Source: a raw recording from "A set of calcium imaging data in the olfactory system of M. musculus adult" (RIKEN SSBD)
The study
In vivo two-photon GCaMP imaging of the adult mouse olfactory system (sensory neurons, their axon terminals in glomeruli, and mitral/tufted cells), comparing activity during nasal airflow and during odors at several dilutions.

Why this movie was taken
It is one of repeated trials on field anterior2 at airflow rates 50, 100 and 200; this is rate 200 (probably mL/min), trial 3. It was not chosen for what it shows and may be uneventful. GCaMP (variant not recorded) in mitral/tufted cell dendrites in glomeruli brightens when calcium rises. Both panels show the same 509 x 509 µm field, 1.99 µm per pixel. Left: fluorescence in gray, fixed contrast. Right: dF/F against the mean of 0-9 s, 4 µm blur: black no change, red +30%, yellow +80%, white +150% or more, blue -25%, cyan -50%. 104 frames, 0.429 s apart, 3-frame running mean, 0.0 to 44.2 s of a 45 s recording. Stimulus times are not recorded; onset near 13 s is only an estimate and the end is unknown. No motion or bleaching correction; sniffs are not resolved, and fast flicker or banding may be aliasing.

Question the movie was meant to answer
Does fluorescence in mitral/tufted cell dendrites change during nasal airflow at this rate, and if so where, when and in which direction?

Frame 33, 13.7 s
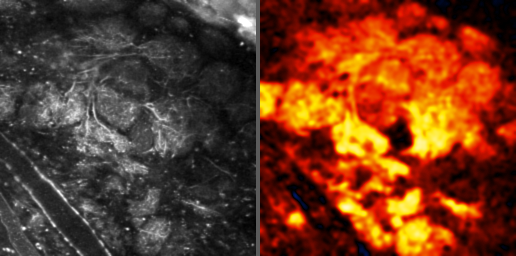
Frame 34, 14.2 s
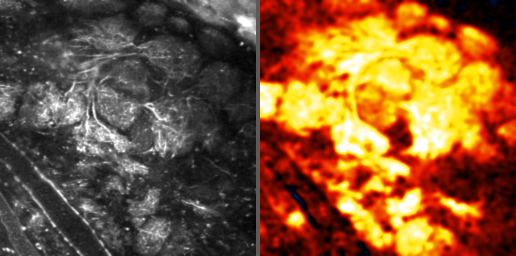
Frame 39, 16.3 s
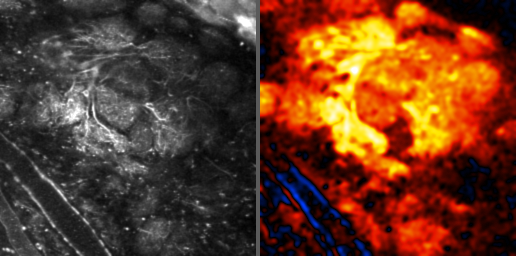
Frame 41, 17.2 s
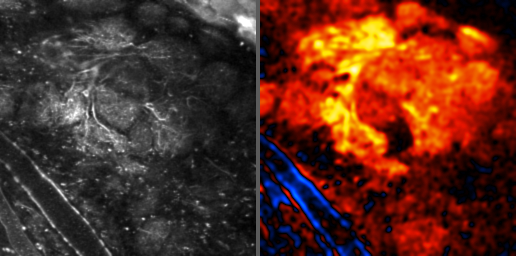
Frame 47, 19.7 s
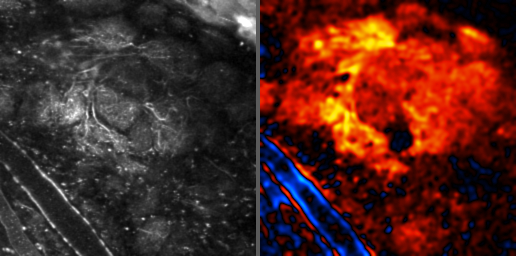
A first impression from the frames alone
A cell body stays dark through the whole airflow response, then fires after flow ends. Seen: from 13.7 to 23.2 s a soma-sized hole near baseline, sometimes slightly below, sits among dendrites that are up by tens of percent. Its position matches, within a few micrometres, the compact body that brightens from 24.9 s, peaks near 28 s and fades after 30 s. The earlier notes describe only the brightening. Inference: this cell is not recruited by the shared drive and is probably held down during flow, which makes inhibition followed by rebound more concrete. It could be a tufted cell of a non-driven glomerulus, or an external tufted cell with strong rebound currents. A second, smaller hole lies beside the triangular body and does not clearly match it, so it may be another silent cell or a capillary.

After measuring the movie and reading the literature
One smell-centre cell fires after its neighbours quiet
In a mouse smell centre, one nerve cell stayed near its resting brightness during strong nasal airflow while its neighbours lit up, then lit up strongly just after they went quiet, in four of four repeats; in the single weak-flow trial examined it lit up several seconds earlier, and why is not known.

The dark spot and the later bright cell are the same object. The hole lies within one pixel of the body that peaks at 28 s, a 14 µm soma already visible before airflow. It is not a capillary, and lateral shifts stay under half a pixel.

What is not shown comes first. No test here can demonstrate inhibition or rebound: that needs spikes or voltage, and flow times. The only hint, a plateau below rest, is 6 to 13% under the whole pre-flow mean after correction for scattered light, but between 0 and about 12% under the last seconds before flow.

What is seen: at onset the soma rises about half as much as its ring, mostly explicable as scattered light. From about 17 to 23 s it sits near rest while neighbours remain bright. It then reaches +124% at 28.3 s. Four of four trials at rate 200 do this, with peaks of +89 to +137%. Among 17 local spots with a late rise in all four trials, it is the only one flat during flow in the two trials checked; the others rise by 26 to 166%. The pattern is therefore reproducible, and it describes one cell, not a class.

Other rates, one trial each, pull in two directions. At 50, neighbouring activity is brief and the cell fires early, from about 17 s, peaking at 21.0 s. That suits release from the neighbours' drive, or a preference for weak flow. At 100, the ring is already down to 6 to 11% of its peak from 17 s, yet the cell waits until about 24 to 25 s and is weaker, +46%. That suits a response to the end of flow, or suppression by something the ring does not report. Onset at 100 and 200 is nearly the same, 24.9 to 25.3 s in 5 of 5 trials. Suppression and release remains my first choice at about 45%, an OFF cell about 25%.

Processing is unlikely to create the burst: frame averaging spans about a second, and the burst is cell-shaped and seconds late. It does limit timing, and unknown detector offset makes percentages approximate. Without scattered-light correction, low thresholds are crossed at onset.

The nearest paper opened, PMC3578271, already reports OFF cells, inhibited cells with rebound, and switching to inhibition at high concentration, for odors. What is left as new is one case under odorless airflow, with an earlier burst at weak flow. The probable source paper could not be read. Next: recorded flow times, varied duration at 50, 100 and 200, and voltage recording.

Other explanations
1. OFF cell locked to the end of flow: about 25%. For: +25% corrected onset at 24.9-25.3 s in 5 of 5 trials at 100 and 200, despite very different residual drive at 100. Against: 17-23 s burst at 50, unless flow was shorter there; end of flow at 50 could not be found.
2. Delayed excitation with non-monotonic intensity tuning (weak flow excites, strong flow suppresses): about 20%. For: burst during probable flow at 50. Against: bursts after drive at 100 and 200 need a further step.
3. Glia or brain-state event: about 5%; cell type unproven, but it recurs with the stimulus in 6 of 6 movies.
4. Drift, focus, bleaching or vessel artefact: about 3%; lateral shift is sub-pixel and the burst is confined to a cell shape. Axial motion not fully excluded.
Separate from these, dF/F dilution by a bright resting soma explains part of the dark look but not the burst.

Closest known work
PMC3578271 (opened), nearest: in vivo juxtaglomerular neurons; among responding cells 3% OFF and 12% INHIBITED; rebound spiking after odor in 4/7 inhibited cells; OFF latency follows stimulus duration; 8 of 492 ON cells became inhibited at high concentration. Same: inhibited/late-firing cells and intensity switching. Different: odor not airflow, and there OFF timing follows stimulus end. Left as new: one case with clean airflow, with an earlier burst at weak flow.
PMC11908152 (passages): non-monotonic M/T glomeruli explained by intra- and interglomerular inhibition; odor, glomeruli, no late single-soma burst in passages read.
PMC8059884 (passages): suppressed M/T calcium signals nearly always came with reduced glutamate input, which speaks against assuming lateral inhibition.
PMC3027679 (passages): flow rate and rat M/T activity, including without odor; no post-flow burst in passages read.
PMC13116878 (passages): airflow and basal glomerular activity; cites Iwata 2017.

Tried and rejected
Capillary: rejected. Lateral motion: rejected. Hole as proof of inhibition: rejected, a bright punctum does it too. Fixing the bleed factor from 74 puncta: too broad (5th-25th percentile 0.35-0.62). Quieter spontaneous activity during plateau: inconsistent (sd 1.3-2.95 against off-period medians 1.7-3.6; one of four trials went the other way). Graded release with residual drive: weakened by rate 100. Parent glomerulus: seen at 200 only. End of flow at 50: inconclusive. Uncorrected traces cross +10% at onset (15.4 s) in 6 of 6 movies and +25% then in 2 of 6, so the late onset times rest on bleed correction or a +50% threshold, which gives 25.3-25.7 s at 200 in both versions. Adjacent triangular soma: responds during flow, second peak at 24.9 s at 200, so it is not a second example.
Processing: the 3-frame mean smears timing by about half a second and cannot make a burst seconds later; gamma 0.8 was undone, detector offset is unknown so percentages are approximate; no identical consecutive frames in the five movies whose result was printed.

